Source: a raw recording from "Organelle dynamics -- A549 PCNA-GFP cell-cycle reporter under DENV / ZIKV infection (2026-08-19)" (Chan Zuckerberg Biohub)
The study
Live A549 human lung adenocarcinoma cells, endogenously tagged with PCNA-GFP, were left uninfected (well B2) or infected at MOI 5 with dengue virus (B3) or Zika virus (B4), 25 fields per condition, and imaged in 3D on the mantis label-free and light-sheet microscope. Seeding was 70,000 cells per well.

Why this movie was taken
It is one dengue field from well B3, part of a collection following a cell-cycle reporter and label-free cell structure with and without infection. It was not chosen for what it shows and may be uneventful. Left: PCNA-GFP fluorescence (white), a reporter of S-phase DNA replication foci. Right: label-free phase of the same field, one plane. No channel reports which cells are infected. 67 frames, 30 min apart, 5 to 38 h after infection; the addition of virus is not filmed. 0.227 µm per pixel. Fluorescence is a projection that may not span the cells' whole depth, shown at fixed contrast with gamma 0.55; the brightest parts can saturate. There is no correction for bleaching, drift or focus. Fields of one well may overlap, so they are not independent replicates.

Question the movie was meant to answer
Over this period after dengue virus was added, how, if at all, do the PCNA-GFP signal, the cell cycle and the appearance of the cells change?

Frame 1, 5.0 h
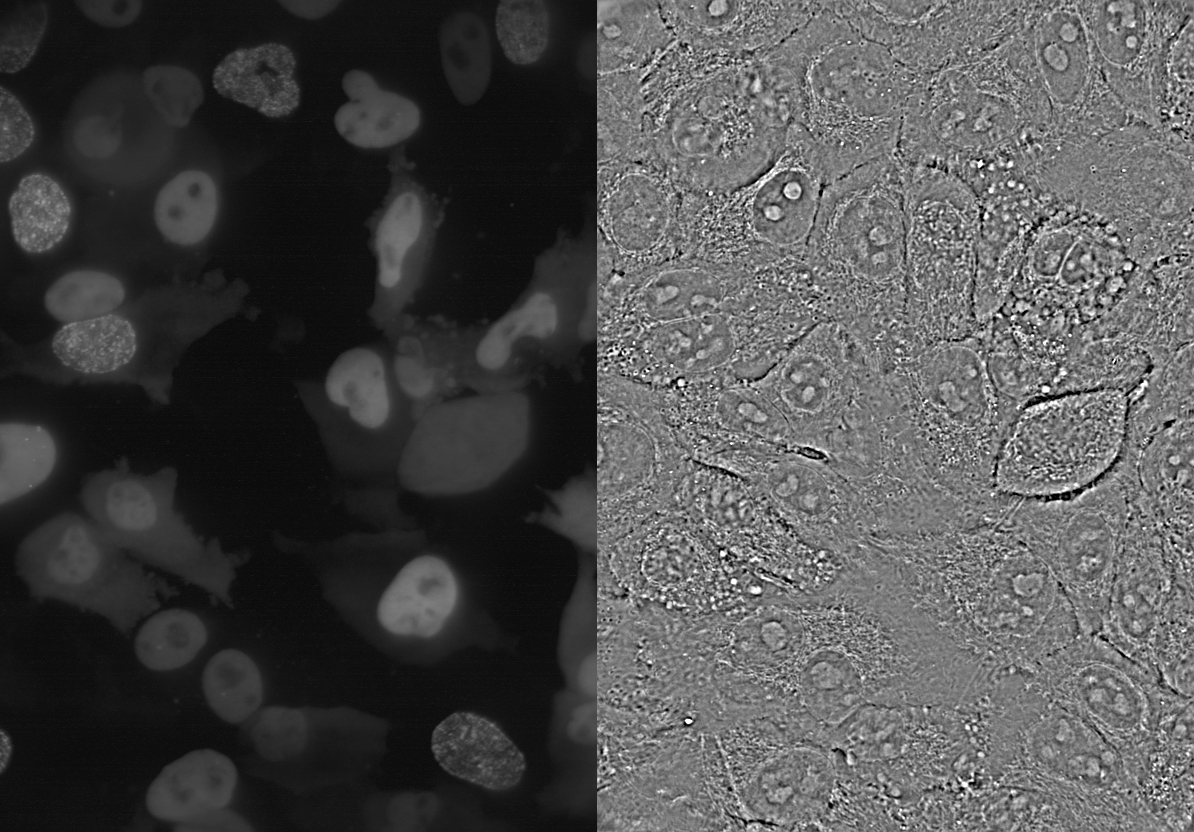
These are A549 lung carcinoma cells in a near-confluent sheet, still cycling out of step with one another. PCNA is the sliding clamp that holds DNA polymerase on its template. It is dispersed in the nucleoplasm in G1 and G2, gathers into replication foci in S phase, and spreads through the cell once the nuclear envelope breaks down.

Here about half a dozen nuclei carry fine PCNA speckles, so these cells are copying DNA. Many others have smooth PCNA excluded from nucleoli, which fits G1 or G2; a single frame cannot separate them. One lens-shaped cell has even PCNA throughout and no visible nuclear boundary, while its phase outline is sharp and retracted, so it is probably entering mitosis. Several cells also hold PCNA in the cytoplasm, which could reflect expression level or physiological state. A few nuclei are bent or lobed, and one cell is packed with round vesicles or droplets, perhaps from stress.

Dengue replicates in the cytoplasm on remodelled ER membranes, so any effect on the cycle would come through host signalling, stress or viral proteins. At 5 h, entry and early translation are expected, but nothing here identifies infected cells, and these oddities may predate the virus. The test is whether cells keep entering S phase and dividing.

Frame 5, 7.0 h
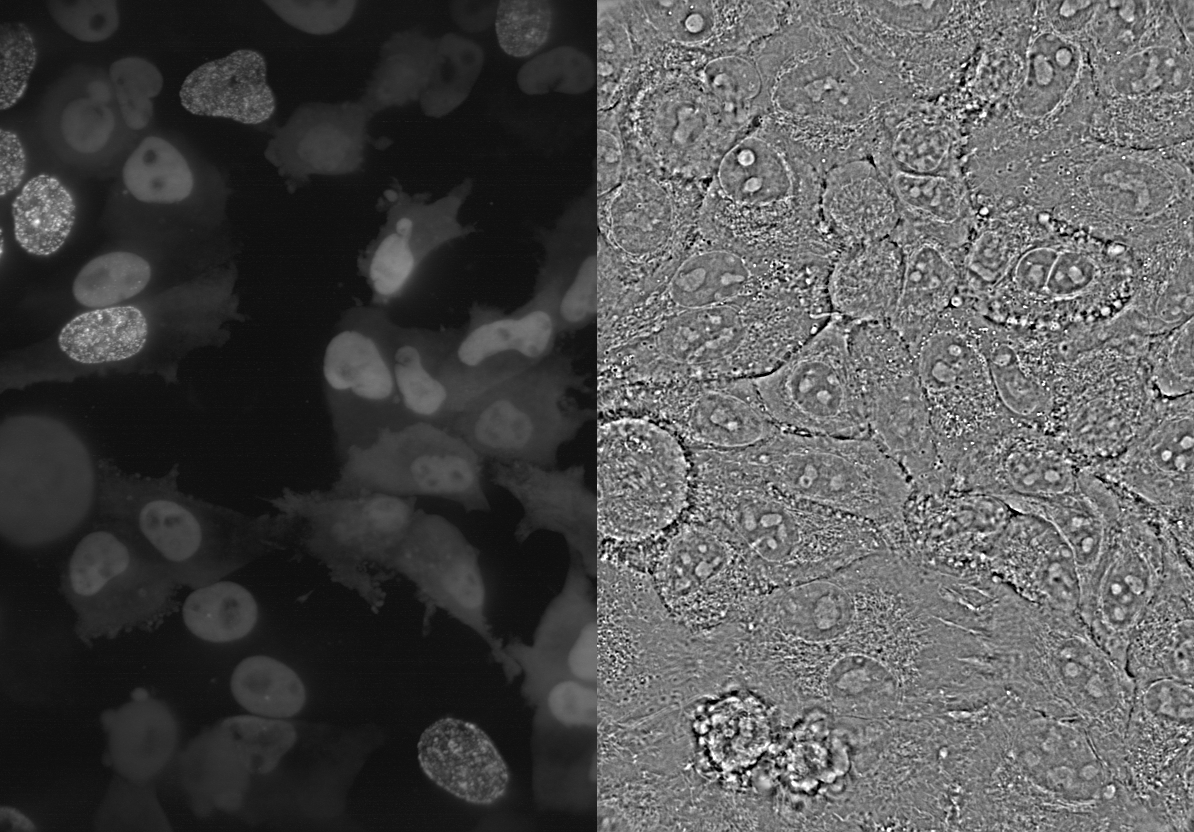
The cells are dividing briskly, with at least five completing mitosis in two hours. The lens-shaped cell was indeed entering mitosis: by 5.5 h it is round, with a PCNA-poor stripe where the chromosomes line up at metaphase, and by 6 h it is two daughters. The bright neighbour with smooth PCNA goes from an intact nucleus to metaphase in 30 min, so it was in late G2 or prophase. A cell with a lobed nucleus also divides, so that shape did not prevent mitosis. Another cell, at the left edge, has just rounded up.

The daughters flatten while PCNA re-enters their rebuilt nuclei, with much still cytoplasmic at 7 h. This suggests that some cells with cytoplasmic PCNA at 5 h were simply newly divided. Two divisions visible in phase have almost no PCNA-GFP, so the reporter misses part of the population.

Speckled nuclei persist, one with coarser foci, probably advancing through S phase. No block to mitosis is apparent, though infection status remains unknown.

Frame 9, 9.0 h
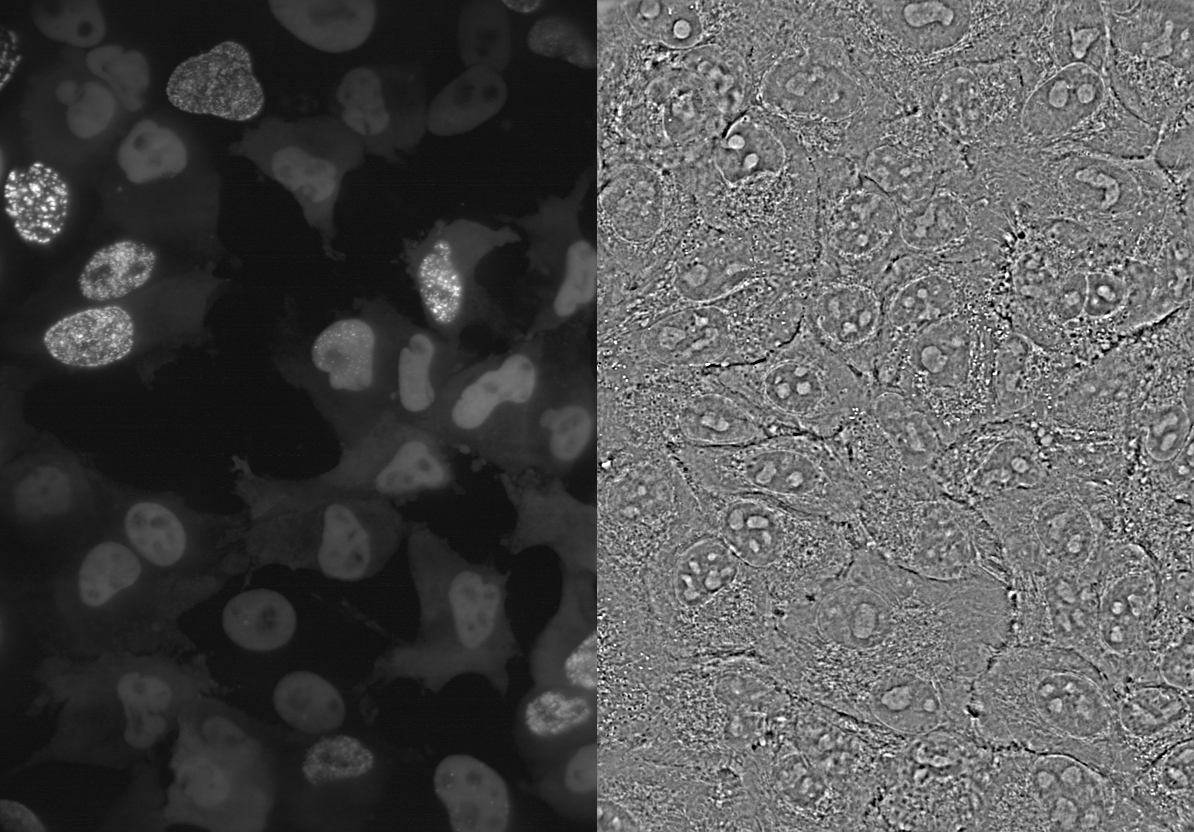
The cells are moving through S phase in both directions. At least four begin copying DNA. The upper nucleus of the left-hand pair, smooth at 7 h, is mottled by 7.5 h; a right-edge nucleus follows by 8 h. A bright, budded nucleus, smooth until 8 h, is mottled at 8.5 h and filled with intense foci by 9 h, while its neighbour acquires its first sparse puncta. Going from smooth to punctate fits clamp loading at newly fired origins. Bright, coarse foci this early need not mean replication stress: uninfected nuclei of this line make the same switch within 30–60 min. Near the bottom, a speckled nucleus coarsens by 8.5 h and is smooth but for a few points at 9 h, so it has probably finished S phase and released its clamps into a G2 pool. The far-left nucleus now has fewer, larger foci, typical of later-replicating chromatin.

The two blebbing, rounded cells flatten and show nuclei again, arguing for recovery after mitosis, not death, and the rounded left-edge cell has flattened by 7.5 h. Recently divided cells have also regained nuclear PCNA. I see no new cell entering mitosis, but two hours is too short to infer a block, or any effect of dengue.

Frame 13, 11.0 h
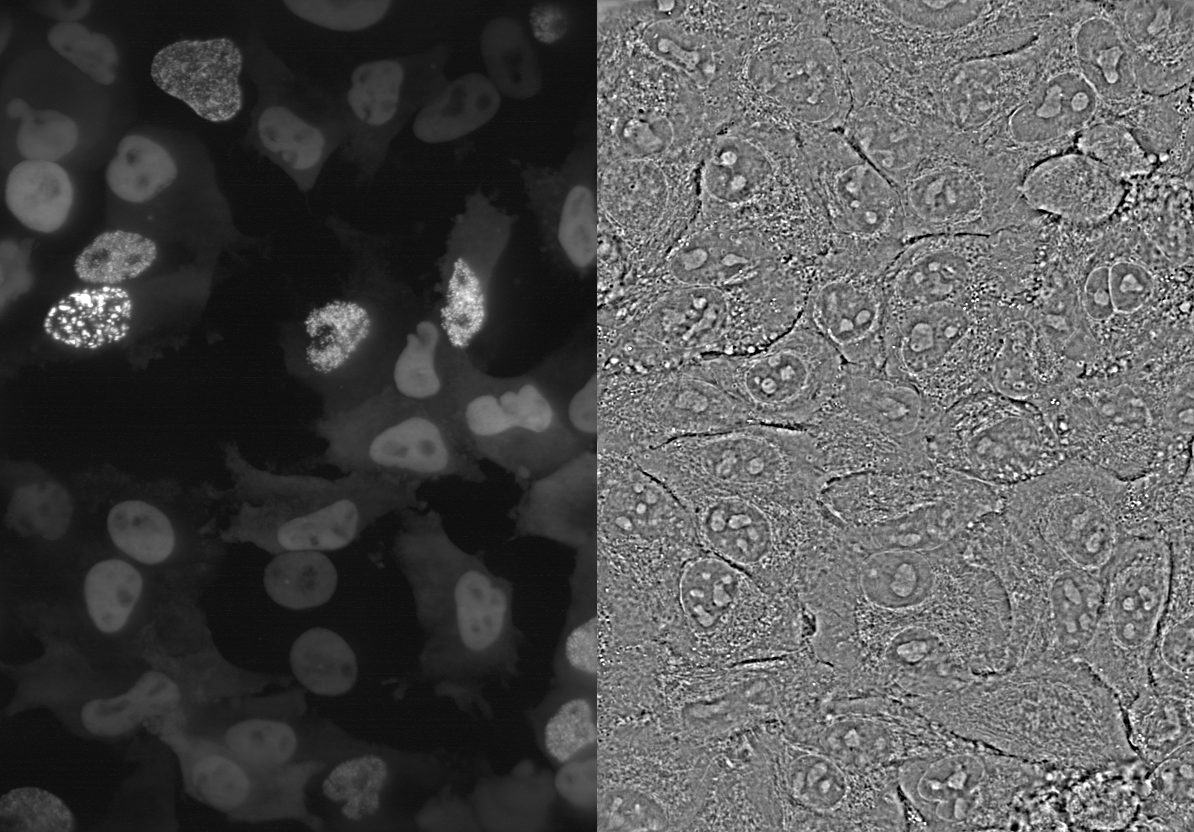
The cells are still moving through every stage of the cycle, with no visible arrest. The far-left nucleus loses its coarse PCNA foci within half an hour, keeping a few bright spots at 9.5 h and at most one or two by 10 h: the last forks finish and the clamps return to a nucleoplasmic G2 pool. The neighbour with sparse puncta at 9 h fills with foci by 9.5–10 h and keeps them, confirming S-phase entry. The bright, budded nucleus also stays punctate, which favours sustained replication. In the left-hand pair, the lower nucleus develops fewer, brighter clusters, as expected for later-replicating chromatin.

Mitosis has resumed. Near the bottom edge, the nucleus that left S phase at about 9 h gives way to dispersed PCNA as its cell rounds at 10.5 h, then blebs at 11 h, probably late in division. Its G2 therefore lasted only about 1.5–2 h, which bears out the reading of smooth PCNA after late clusters as completed replication. A PCNA-poor cell at upper right retracts and becomes two adjacent bodies, probably daughters. The lull before 9 h was therefore no lasting block, but uninfected cells could account for all of this.

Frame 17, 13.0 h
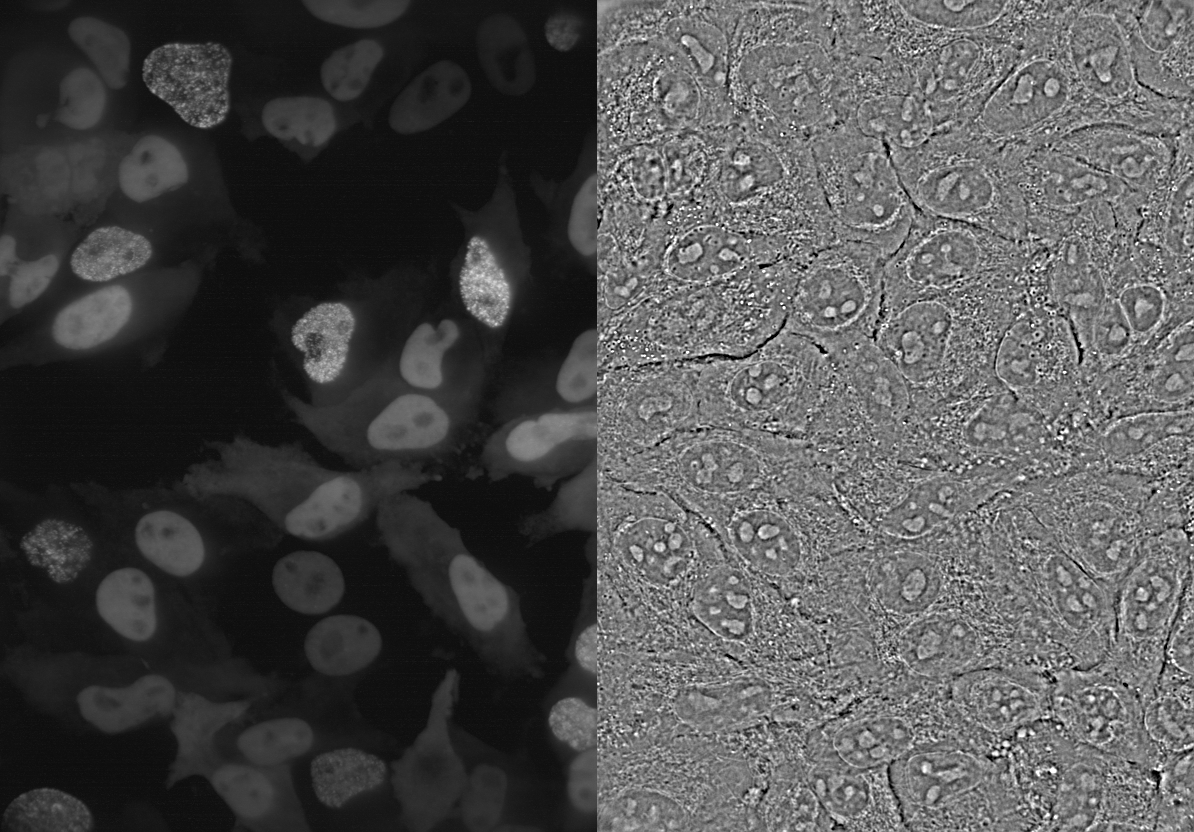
The cells are still both finishing S phase and dividing, now 13 h after virus was added. In the left-hand pair, the lower nucleus goes from bright, clustered PCNA at 11 h to a few residual spots at 11.5 h and a smooth pool by 12 h. This supports the earlier late-S reading: the last replication sites finish and release their clamps. Its neighbour stays speckled. A dim nucleus farther down the left side gains clear puncta by 12.5–13 h, probably entering S phase.

Just above the pair, the far-left nucleus that finished S phase by about 10 h now divides: its cell rounds at 11.5 h, blebs at 12 h, and leaves two adjacent nuclei with PCNA still largely cytoplasmic. Its G2 thus took about 1.5 h, much like the bottom-edge cell's. A PCNA-poor cell at lower right shows a metaphase-like plate at 11.5 h and two nuclei by 12.5 h, so mitosis is not prolonged. The blebbing bottom cell is spreading again.

The two bright central nuclei keep replicating, their foci somewhat finer. Nothing here yet distinguishes a dengue effect from normal cycling.

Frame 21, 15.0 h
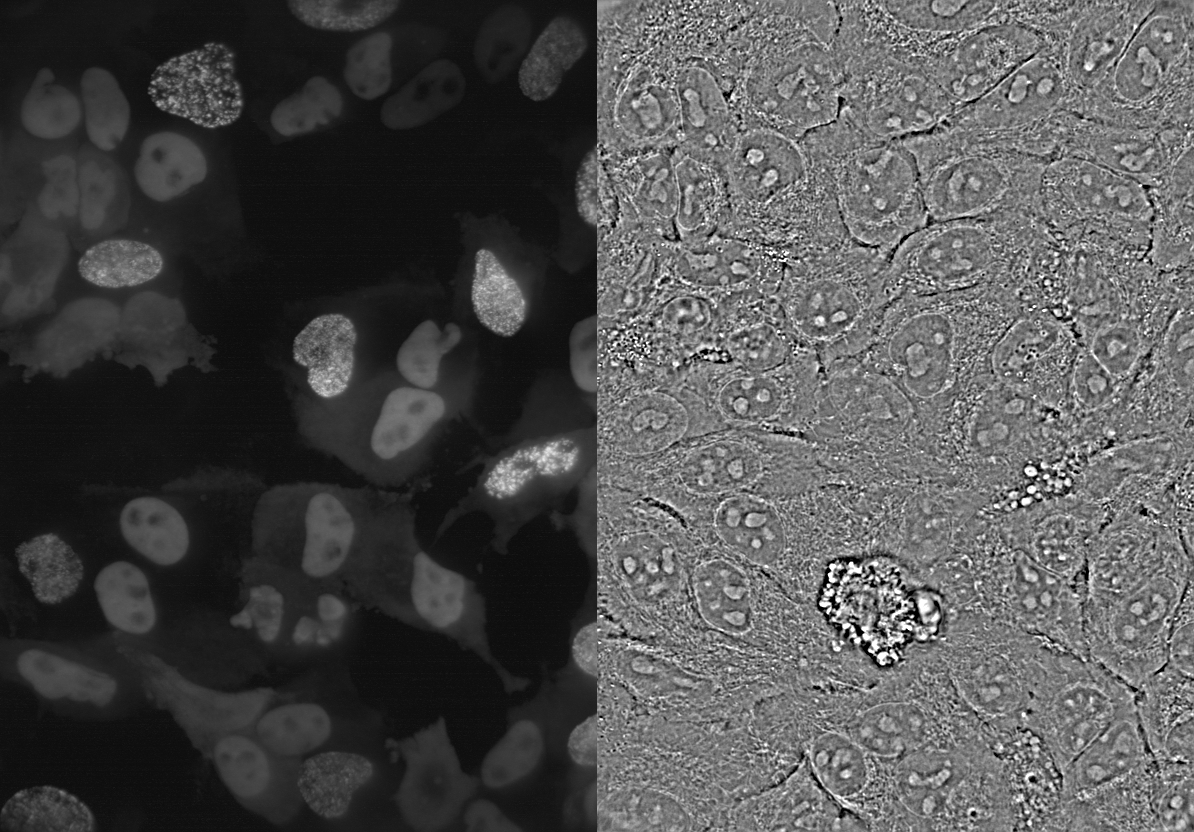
The first clear cell death appears while its neighbours keep cycling. Near the field centre, two dim, smooth nuclei are intact until 14 h. By 14.5 h they have shrunk and become mottled inside what looks in phase like one blebbing body, and by 15 h they are in fragments. This is apoptosis-like, probably of a binucleate cell. Unlike the earlier post-mitotic blebbing, the nuclei break up instead of re-forming. Dengue can trigger apoptosis, but one death, possibly in an already abnormal cell, cannot be assigned to it.

The lower nucleus of the left-hand pair, smooth since 12 h, confirms its G2 reading: the cell is round at 13.5 h and two spreading daughters by 14 h. Its G2 lasted about 1.5 h, as in the far-left cell.

Near the right edge, a bright smooth nucleus turns punctate within 30 min, at 13.5 h, and its foci then coarsen. It is probably loading PCNA at S-phase entry. Coarse foci so soon are also seen at S-phase entry in uninfected cells of this line, so they are weak evidence of replication stress, as are the vesicles beside the nucleus. Another nucleus near the top right gains puncta, so S-phase entry continues.

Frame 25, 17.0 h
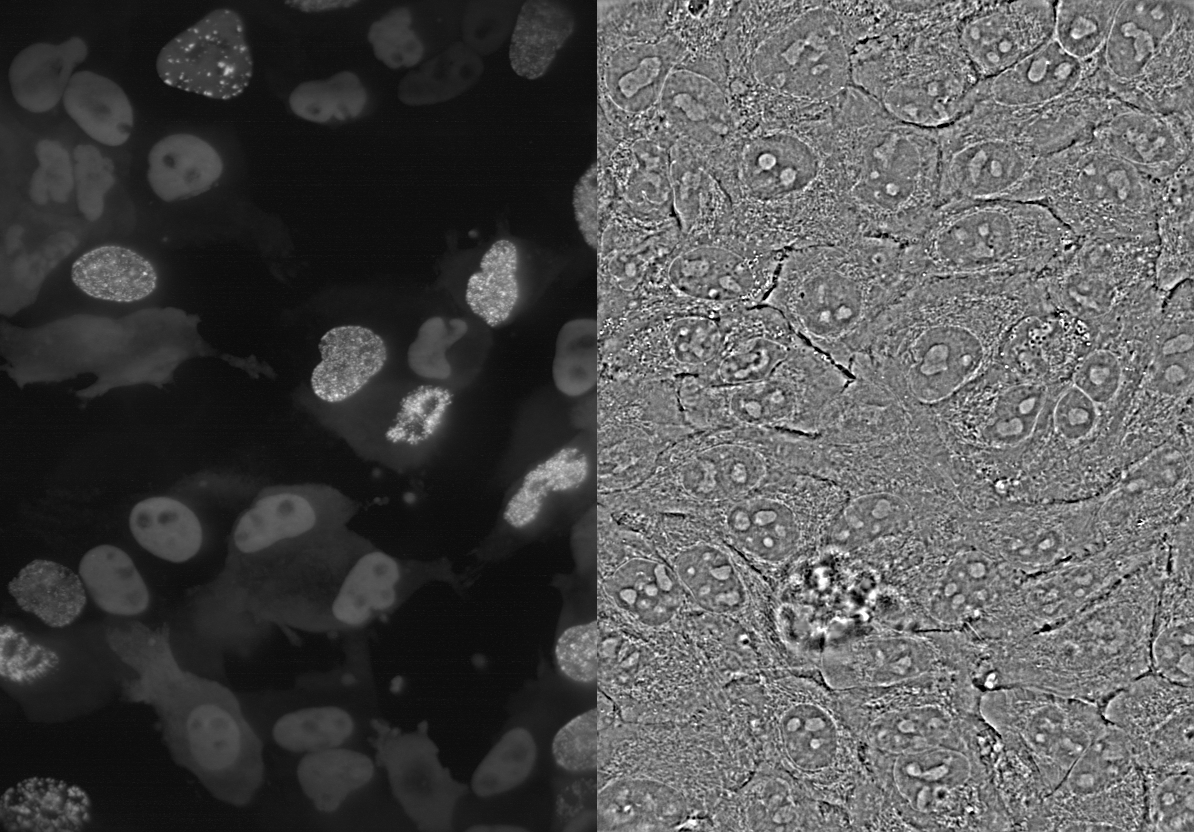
Cells are still moving both into and out of DNA replication, and they start it abruptly. The lower nucleus of the central group has smooth PCNA at 15.5 h, is mottled at 16 h, and by 16.5–17 h carries coarse foci while the nucleus shrinks, from roughly 180 to 125 µm² in outline. A nucleus at the lower left edge follows a similar sequence. Both have pulled free PCNA onto chromatin, most likely at S-phase entry. The coarse foci and smaller outline do not single out stress: an uninfected nucleus shrank just as much, from about 240 to 155 µm², as its first foci appeared. The earlier bright central nuclei stay punctate without fragmenting, so this pattern need not mean death.

At the top, the triangular nucleus gathers PCNA into brighter clusters, then keeps only scattered spots by 17 h, as in late S. A lower speckled nucleus becomes smooth by 16 h, probably S-phase exit.

The dying cell's nuclei round into separate bodies, then largely disappear from fluorescence by 16.5–17 h while debris remains in phase, supporting apoptosis. I see no clear PCNA-labelled mitosis, but two hours is too short to infer a block.

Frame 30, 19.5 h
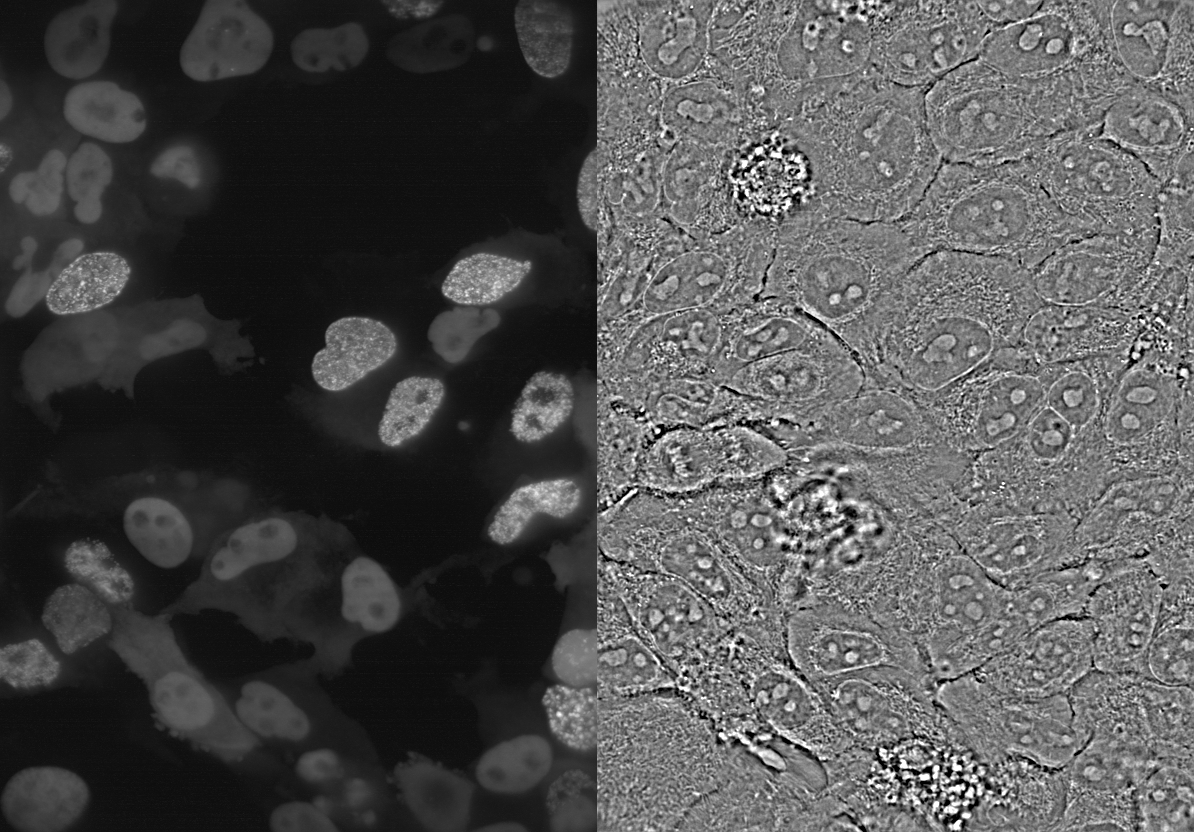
More cells are now dying while their neighbours keep cycling. The upper-left cell, with smooth PCNA in an intact nucleus until 19 h, has a shrunken nucleus inside a rounded, granular body by 19.5 h. Near the bottom, the lower nucleus of a smooth pair, which had left S phase at about 16 h, is lost as a blebbing body forms by 19 h, leaving fragments. A similar body appears at the top edge from 17.5 h. These look apoptotic and may reflect dengue, but crowding or handling stress could also contribute, and infection is unmarked.

Replication still starts and finishes. The right-edge nucleus turns from smooth to coarsely punctate between 18 and 18.5 h, and a lower-left one does so by 18 h. The lower central nucleus, coarse and shrunken earlier, enlarges as its foci become finer, favouring S-phase entry over impending death. The triangular and bottom-left nuclei become smooth by 17.5 and 18.5 h, probably entering G2.

PCNA-poor cells round up in phase at 18 h, and one at left shows plate-like chromatin at 19.5 h, so mitosis apparently continues too.

